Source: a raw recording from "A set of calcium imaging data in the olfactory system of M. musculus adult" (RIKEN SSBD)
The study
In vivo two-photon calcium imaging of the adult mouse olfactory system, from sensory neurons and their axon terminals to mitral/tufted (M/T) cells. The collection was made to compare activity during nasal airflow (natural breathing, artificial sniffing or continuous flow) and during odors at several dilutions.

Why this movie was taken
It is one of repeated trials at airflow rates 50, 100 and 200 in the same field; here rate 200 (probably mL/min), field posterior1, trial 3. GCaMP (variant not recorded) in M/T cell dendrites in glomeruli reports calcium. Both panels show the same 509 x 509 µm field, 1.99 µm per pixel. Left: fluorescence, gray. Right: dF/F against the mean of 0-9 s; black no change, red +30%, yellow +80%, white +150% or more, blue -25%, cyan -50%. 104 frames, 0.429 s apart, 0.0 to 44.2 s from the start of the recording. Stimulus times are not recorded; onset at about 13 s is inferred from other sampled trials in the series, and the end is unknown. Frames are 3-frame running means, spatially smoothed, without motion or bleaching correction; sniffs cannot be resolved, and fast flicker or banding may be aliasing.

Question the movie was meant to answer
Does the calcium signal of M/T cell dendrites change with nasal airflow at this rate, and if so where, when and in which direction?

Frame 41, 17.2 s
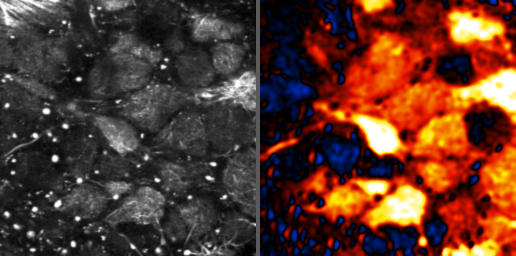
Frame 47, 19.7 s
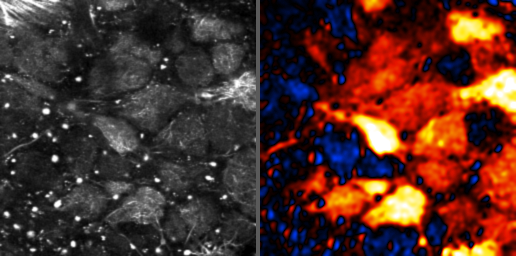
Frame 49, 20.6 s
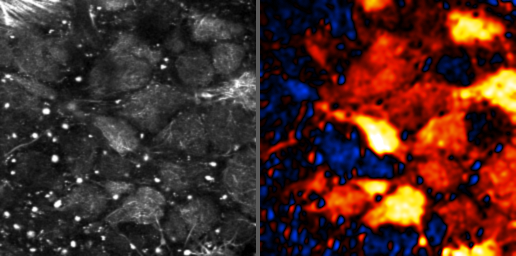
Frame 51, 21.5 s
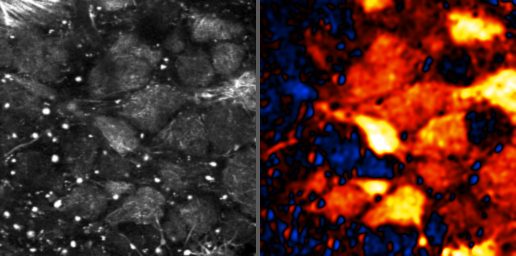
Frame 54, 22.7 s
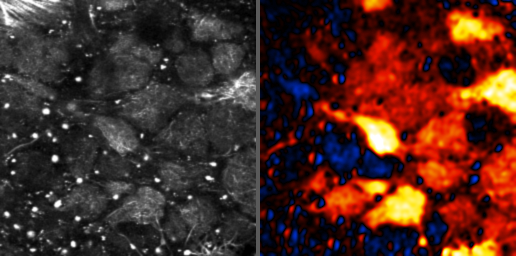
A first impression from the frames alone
The suppressed pair is ringed by the glomeruli with the slowest offset. Seen: the two clearest decreases are adjacent. Around them lie the teardrop, the small tuft above the lower-central one, its lower-left neighbour and the glomerulus to the right, which are the same ones that keep gain after 24.5 s. The decreases sit beside bright tufts, so out-of-focus spill would hide rather than create them. Suppression lifts mostly by 25.3-25.7 s while the teardrop and small tuft are still about 33-38% up. Inference: this could be a local centre-surround arrangement, but the early recovery suggests the inhibition follows the shared fast drive rather than the lingering activity of nearest neighbours. Lost spontaneous input is an alternative.

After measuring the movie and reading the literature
Airflow dims two glomeruli; source of dimming unresolved
In four of four strong-airflow trials in one field, two neighbouring glomeruli lose about 15% of their calcium signal while most others brighten, and slow-to-fade glomeruli lie close by, but the timing cannot say whether those neighbours cause it.

Whether the dimming of two glomeruli is caused by their slow-fading neighbours cannot be decided here. Terminal imaging, GABA block and other fields are needed and were not available.

What is seen is solid. In 4 of 4 trials at airflow rate 200, the left tuft (A) drops 12-15% and the tuft beneath the teardrop (B) 16-17%, far outside baseline windows. Trials are independent, focus dots hold steady, and the drop ends sharply at bright neighbours. Averaging or smoothing could not have made it. The two tufts are not alike: B first brightens 75-90% and then falls, while A falls with little early rise and then rebounds 12-26%.

The teardrop, small tuft, lower-left and right glomeruli are the slow ones in 4 of 4 trials. "Ringed" is too strong: the right one is farther away than a fast glomerulus, and the pair is only 2 of 4 reproducibly suppressed patches. Closeness to slow glomeruli is greater than label-shuffling gives (p = 0.018 for the pair, 0.010 for all four decreases), which counts for a local arrangement. But slow glomeruli are clustered themselves (p = 0.026), depth does not track distance (p = 0.26), the test followed the observation, and it is one field.

The first reader inferred from early recovery that inhibition follows the fast shared drive. My measurements conflict. For it: B is near baseline in 4 of 4 trials and A above baseline in 3 of 4 while the teardrop and small tuft remain up 56-79%; at rate 50 A is unsuppressed with the teardrop up 129%; at rate 100 the pair recovers with the fast glomeruli. Against it: at rate 200 the pair's half-recovery follows that of every clearly fast glomerulus in 4 of 4 trials and falls close to the teardrop's and small tuft's half-decay, A later than the teardrop in 4 of 4. B stays at -8% at rate 50 after most fast drive ends, and regression and the flow trend do not separate the sources. Differences below about 0.4 s are within the averaging. Lost sensory drive or adaptation remains equally possible, especially for B.

The nearest paper opened, PMC8474650, already reports suppressed and off-responding M/T glomeruli to odor, and PMC11908152 suppression that grows with excitation. What may be new is only the airflow setting and the position beside slow glomeruli, in one field; the probable source paper was not readable. I score it a repeatable case of a known phenomenon with an unproven spatial cause.

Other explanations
1. Local inhibition by slow neighbours, about 20%. For: label permutation p = 0.018 for the pair and p = 0.010 for all four decreases; half-times close to T/S at rate 200; B at rate 50. Against: the slow glomeruli are themselves clustered (p = 0.026), so closeness may be incidental; band and lower-right patch alone p = 0.15 and 0.44; depth versus distance not significant (rho 0.39, p 0.26, 10 ROIs); suppressed pixels a median 40 µm from slow pixels against 50 µm for other non-excited pixels, a small difference not tested for significance; N and R linger far beyond the recovery. The permutations are post hoc, one field.
2. Lost spontaneous or receptor drive, or self-adaptation, about 35%. For: B's +75 to +90% transient before its fall; A's spontaneous fluctuations (baseline sd 6.2% in this trial). Against: A shows no clear early excitation. Untested: no terminal imaging of this field.
3. Vascular or intrinsic darkening, about 5%: untested; sharp glomerular borders argue against it.
4. Motion, focus, bleaching, about 3%: dots -1.1 to +0.4%, shift at most 0.5 px, recovery.
5. Spill or filter halo, about 2%: flat negative profile up to sharp edges.

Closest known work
NEAREST: PMC8474650 (opened at passages). Same: two-photon M/T glomerular output with 9/500 suppressed, 28/500 on-and-off, and other mixed types. Differs: odor rather than airflow; no position relative to slow glomeruli in the passages read. Left as new: only that this occurs with airflow in one field beside slow-offset glomeruli, mechanism unknown; and the unread probable source may already show it.
PMC11908152 (passages): M/T suppression grows with excitation (r = -0.67 pooled); odor, awake.
PMC6367436 (passages): lateral inhibition from unorganized glomeruli, constant to 1 mm; cites one earlier patchy centre-surround study, not opened. Optogenetic, spikes.
PMC4801895 (passages): distance-dependent, asymmetric inhibition, under 50 ms; optogenetic.
PMC13116878 (passages): airflow contributes to basal glomerular activity.
PMC3610170 (passages): odor M/T imaging; centre-surround only in a cited reference. PMC4219419 (opened, no match).

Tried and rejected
Rejected: duplicate files (residual |r| at most 0.054); drift, focus and bleaching; spill or halo. Not discriminating: regression, distance-depth correlation, flow trend. Withdrawn after a check: my earlier statement that the pair recovers before its neighbours fade, and the weight I had put on remote decreases (by nearest-pixel distance they lie 66 and 21 µm from slow pixels, against 208 and 158 µm by mean centre distance). Rate-50 half-times of fast glomeruli were unusable because their plateaus are near zero.
Processing: 3-frame averaging (1.3 s span) with calcium decay blurs onset and offset by up to about one frame each way, so half-time differences under about 0.4 s (T v S v B) are not interpretable. It cannot create an 8-bit, 4-trial drop lasting several seconds. Smoothing cannot create negative signal beside brighter tissue. The choice of 0-9 s baseline affects A most. The undisclosed detector offset would make true percent drops larger. ROIs were hand-placed; a check repeats detection without ROIs.

